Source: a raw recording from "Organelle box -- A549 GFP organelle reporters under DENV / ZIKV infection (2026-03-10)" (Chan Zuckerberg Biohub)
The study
Live A549 human lung adenocarcinoma cells, each well carrying one GFP-tagged organelle marker, were imaged in 3D every 6 h on a spinning-disk confocal: two uninfected replicate wells, one Dengue-infected and one Zika-infected. The collection allows each marker to be compared across these conditions.

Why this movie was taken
It is one field of an uninfected control, well A5, one of 29 control fields (wells A5 and B5) for this marker; nobody chose it for what it shows. Left: GFP-tagged G3BP1, a marker for stress granules, as the archive's maximum projection, which may not span the cells' whole depth; gamma 0.7, and the brightest parts can saturate. Right: label-free phase of the same field, one plane, reconstructed from brightfield. No virus was added. Scale 0.353 µm per pixel. Only 4 frames, at 0, 6, 12 and 18 h after the first, so cells can move, divide or detach unseen between frames. Contrast is fixed; bleaching, drift and focus are not corrected. Fields of one well may overlap and are not independent replicates.

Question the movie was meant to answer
Without virus, how is G3BP1-GFP distributed in the cells, and do its distribution, cell shape or cell number change over 18 h?

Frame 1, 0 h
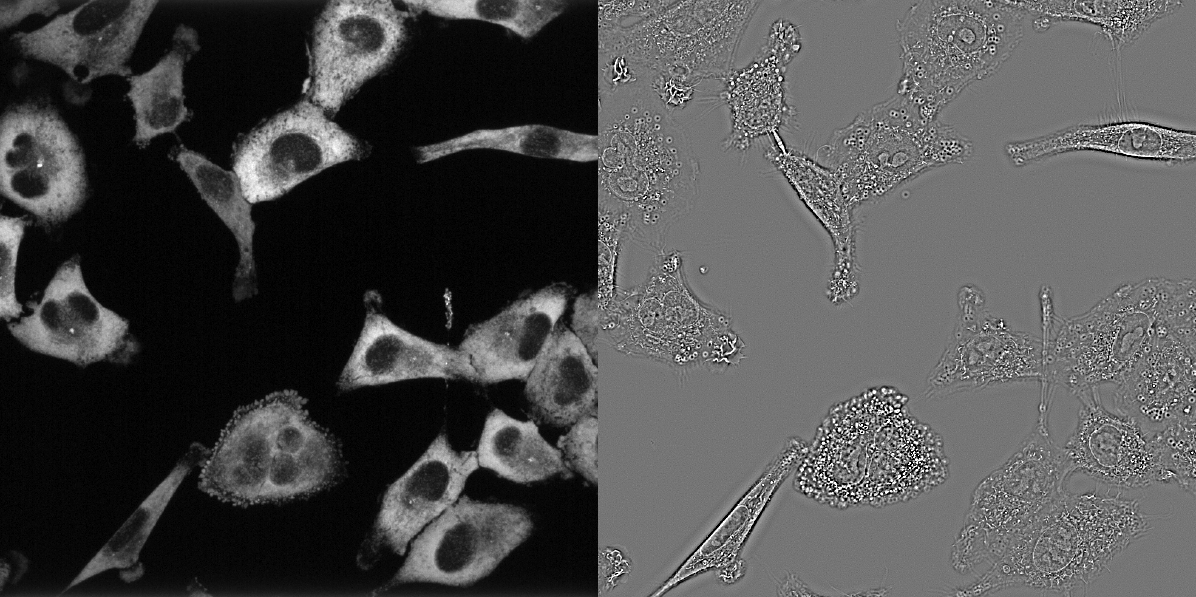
These A549 lung adenocarcinoma cells are in an unstressed resting state as far as G3BP1 reports. G3BP1 is an RNA-binding protein that normally stays dispersed in the cytoplasm. In other work, when stress blocks translation initiation, mRNA released from polysomes drives G3BP1 to condense into stress granules [PMC10824102], within tens of minutes in arsenite-treated cells [PMC12511761]. Viral RNA can trigger this through PKR, and flaviviruses often suppress it [PMC6613768], so this virus-free well sets the baseline.

Here G3BP1-GFP fills the cytoplasm almost evenly and is largely excluded from nuclei, with small dark gaps that are probably vesicles or other organelles. No cell shows the many large foci of a granule response. Several cells carry one or a few small puncta, often in a dimmer zone beside the nucleus; that zone may be the Golgi-centrosome region, and the puncta's identity is unknown. Brightness differs between cells, probably reflecting expression and thickness.

The cells are sparse, about 22 including those cut by the edge, some spread and some spindle-shaped, joined by contacts and thin processes; one GFP-containing strand with a swollen tip could be a retraction fibre or tether. Some cells have lobed or multiple nuclei. One large dim body, touched only by the tip of a spindle-shaped neighbour, is covered in small blebs and holds several rounded compartments from which G3BP1 is less clearly excluded. It may be one cell with a lobed nucleus, or two closely apposed cells with nuclei on either side of a faint internal boundary. Blebs form in mitosis and locomotion as well as in injury [PMC4632591], so it could be respreading after division, retracting or damaged, yet its G3BP1 has not formed obvious granules.

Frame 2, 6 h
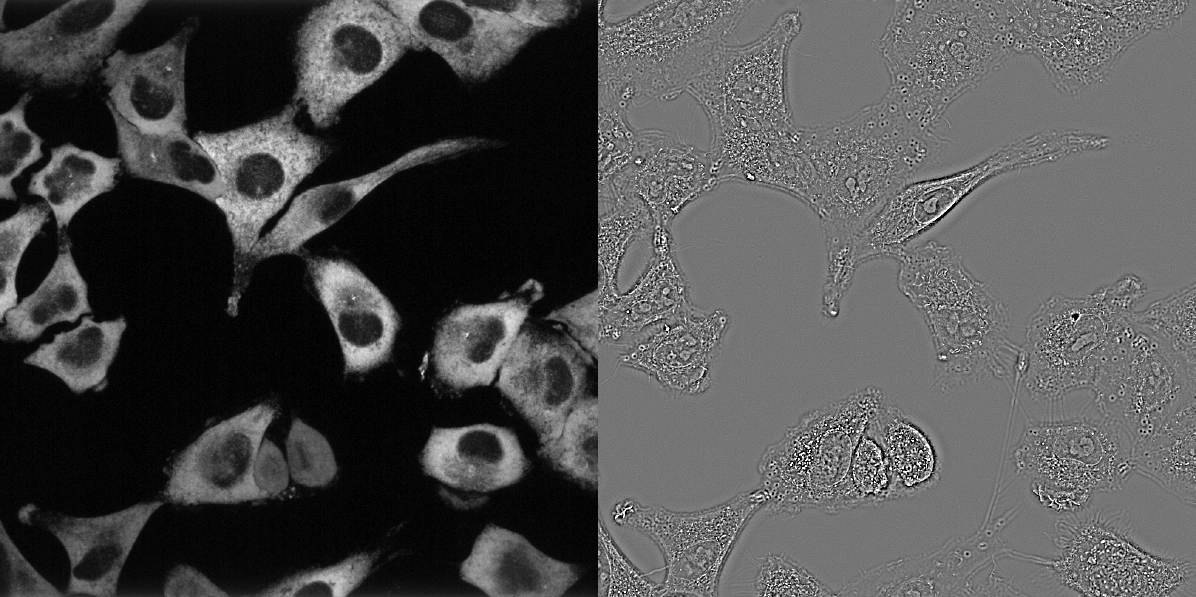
The cells have rearranged without mounting a stress-granule response: G3BP1-GFP still fills the cytoplasm and remains largely excluded from most nuclei. Small puncta again sit in the dimmer juxtanuclear zone of a few cells. They have not become numerous or spread, which favours a local structure over a general translation-stress response, although six hours could hide a brief one.

Motility is a main change. A spindle-shaped cell, probably the one formerly isolated, now touches the bright polygonal cell, a displacement of roughly 75 µm, and the polygonal cell has spread and dimmed, probably by thinning. A triangular cell appears to have separated from its neighbour. The bright strand nearby is the swollen tip of a straight process, now about 70 µm long, which still runs to the cells below, so it is better read as a persistent retraction fibre or tether than as torn membrane.

Numbers have also risen, from about 22 to 28 cells with edge cells counted. On the left, a cell with a two-lobed nucleus has given way to two smaller cells with nuclei of about 120 and 140 µm² in place of one of 190 µm², which fits a division, though immigration is not excluded.

Where the blebbing body stood, a spread, smoother cell lies beside two rounded, compact bodies. Residual blebs on the spread cell's margin suggest it belonged to that body and survived. G3BP1 is almost evenly spread through the compact bodies; one holds a dark slit and the other only a faint patch, as expected of recently divided cells whose nuclei have not fully re-formed, though rounded neighbours or fragments remain possible.

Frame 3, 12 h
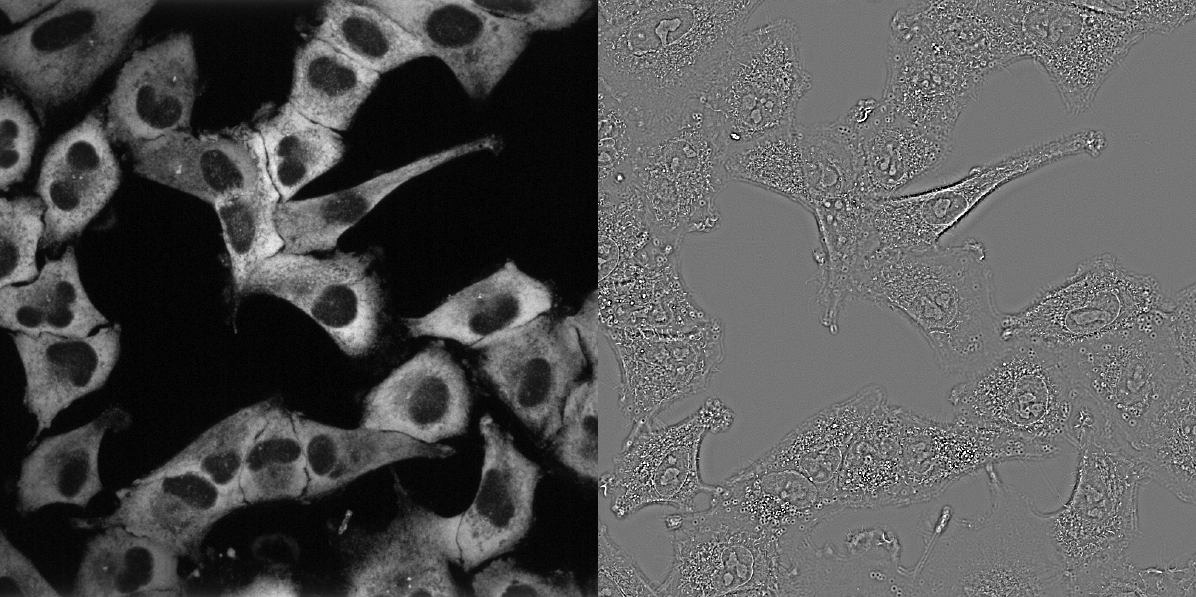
The population is growing by division and closing into groups while G3BP1 reports no stress-granule response: it remains diffuse and nucleus-excluded, with no widespread granules. One elongating cell on the right still has a bright juxtanuclear punctum where it had one at 6 h, probably a stable local structure rather than a passing stress response.

Two single cells have very probably divided. The bright polygonal cell of the central group, whose one nucleus covered about 220 µm², is replaced by two equally bright cells with nuclei of about 150 µm² each, parted by a straight seam. In the upper group one nucleus of about 230 µm² has likewise given way to two of about 170 µm² in adjoining cells. Smaller paired nuclei in cells of matching G3BP1 level are what sisters should show, although neither mitosis was captured.

The two compact bodies are also best read as newly divided daughters, not fragments. At 6 h they were rounded and lacked clear nuclei, one with a dark slit as condensed chromatin would look. A chain of spread cells with four well-defined, G3BP1-poor nuclei now occupies that place, consistent with nuclear reassembly and respreading. The fourth nucleus could come from division of the spread cell, or from a migrant.

Migration continues: the formerly separate central cell has joined the cluster. Narrow dark seams separate many neighbouring cytoplasms, so these cells touch without fusing, while the bright central cell seems to overlap its dimmer neighbour.

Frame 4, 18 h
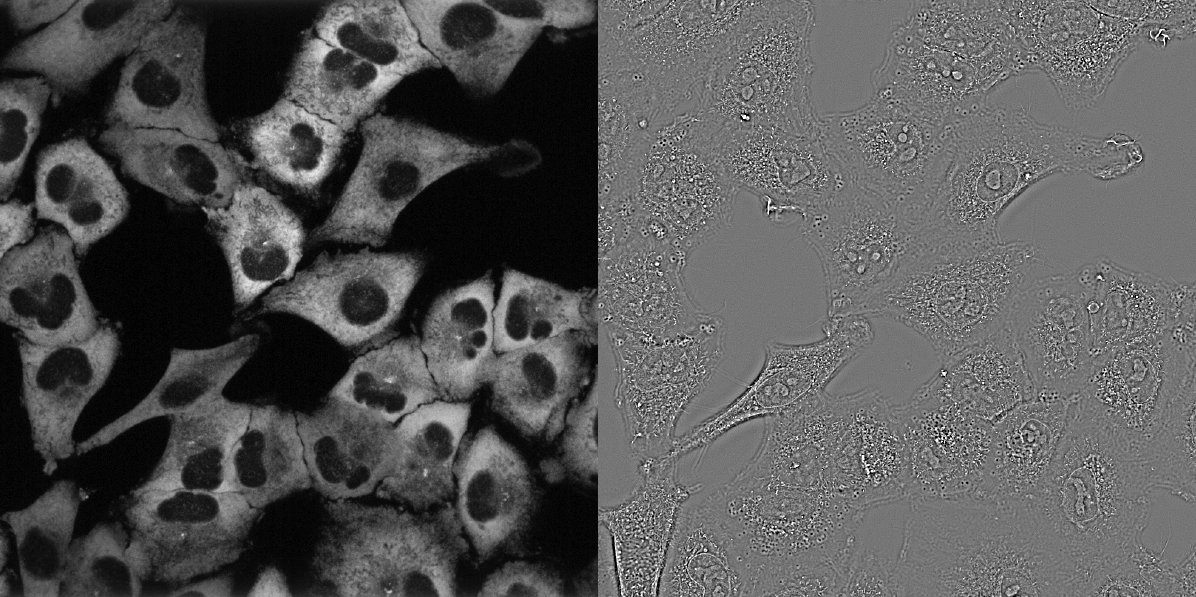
Through the last frame these uninfected cells give no sign of a widespread stress-granule response: G3BP1-GFP remains diffuse and nucleus-excluded as the culture fills in. Small puncta persist, several sitting in a dimmer patch within the hollow of an indented nucleus. The centrosome and Golgi often occupy that position, which strengthens the local-structure reading, though no marker identifies them.

Cells have crowded together on the right, where about four now lie in the area held by two single cells at 12 h. Two neighbours share a straight seam and each has small, G3BP1-poor bodies beside a larger nucleus. They could be sisters from a faulty division, with micronuclei or nuclear lobes, but no mitosis was caught and migration may contribute. The whole field now holds about 37 cells, against 33 at 12 h, with edge cells counted.

The long-tailed cell has broadened and flattened its far tip, consistent with protrusion and spreading. A spindle-shaped cell, perhaps from the lower left, now enters the open gap. Cytoplasms in the central cluster have drawn apart in places, so its contacts are remodelling, although lamellae too thin to show much GFP still lie in some of these gaps.

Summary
G3BP1 is an RNA-binding protein that normally stays dispersed. In other work, it condenses with mRNA released from polysomes when initiation is blocked [PMC10824102]. In these virus-free A549 cells, G3BP1-GFP remained diffuse in the cytoplasm and largely excluded from nuclei from 0 to 18 h, with only sparse puncta, often beside the nucleus.

The population was more dynamic. At 0 h, sparse cells were linked by contacts and thin processes, and one body, a single cell or two apposed ones, was covered in blebs without obvious granules. By 6 h, cells had moved and spread, a two-lobed cell on the left had given way to two smaller ones, and a spread cell with two rounded, compact bodies stood where the blebbing body had been. By 12 h, a chain of spread cells with distinct nuclei occupied that place, so the compact bodies were probably newly divided daughters. Two other single cells had become matched pairs with smaller nuclei, and groups closed up along narrow seams. By 18 h, more cells filled the field and some contacts in the central cluster had opened. Growth and migration probably both contributed, without evident stress granules.

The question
This movie answers the question partly. All four frames show the same G3BP1-GFP pattern: diffuse cytoplasm, dark nuclei, sparse puncta and no widespread granules. The density of small foci stayed low and matched two other uninfected fields. The same marker, shown the same way, condenses into many bright foci in some cells of one Zika and one Dengue field, so such a response would have been seen. That is clear for these time points, but granules can assemble and dissolve well within six hours, and the projection may miss some depth.

Shape changed in individual cells through spreading, elongation and tip flattening, seen by comparing successive frames. Cell number rose from about 22 at 0 h to 28, 33 and 37 at 6, 12 and 18 h, counting partial edge cells by eye, and cells came to cover about 60% of the field instead of a third. Divisions very probably occurred between 6 and 12 h, where single nuclei of about 220–230 µm² were replaced by pairs of 150–170 µm², and probably before 6 h too, but no mitosis was caught and immigration cannot be excluded as a contributor. One field cannot represent the wells.

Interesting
1. Small G3BP1 puncta recur in a dim zone beside the nucleus, sometimes within its hollow (0–18 h), and also in other uninfected fields. They could be RNP condensates, material near the centrosome or Golgi, or tag aggregates. Their recurrence is clear; their identity is not. Staining for pericentrin, GM130 and TIA1, plus cycloheximide, an inhibitor of typical stress granules, would help separate these.

2. Lobed, indented or multiple nuclei are present throughout, and at 18 h two neighbours have small satellite bodies. Faulty mitosis, crowding, imaging stress or ordinary A549 aneuploidy could explain this. I am confident of the irregular shapes, but an increase over time is not established, and other uninfected fields show such nuclei from the first frame. A DNA and lamin label, imaged every few minutes, with unimaged and untagged controls, would test it.

3. The blebbing body at 0 h gave way to a spread cell, still with a few blebs, and two compact bodies by 6 h. Blebbing may have accompanied division or respreading, or been reversible injury; survival and division nearby argue against death, but the lineage is uncertain. Confidence is low. Faster imaging with histone, membrane and caspase reporters would show its fate.

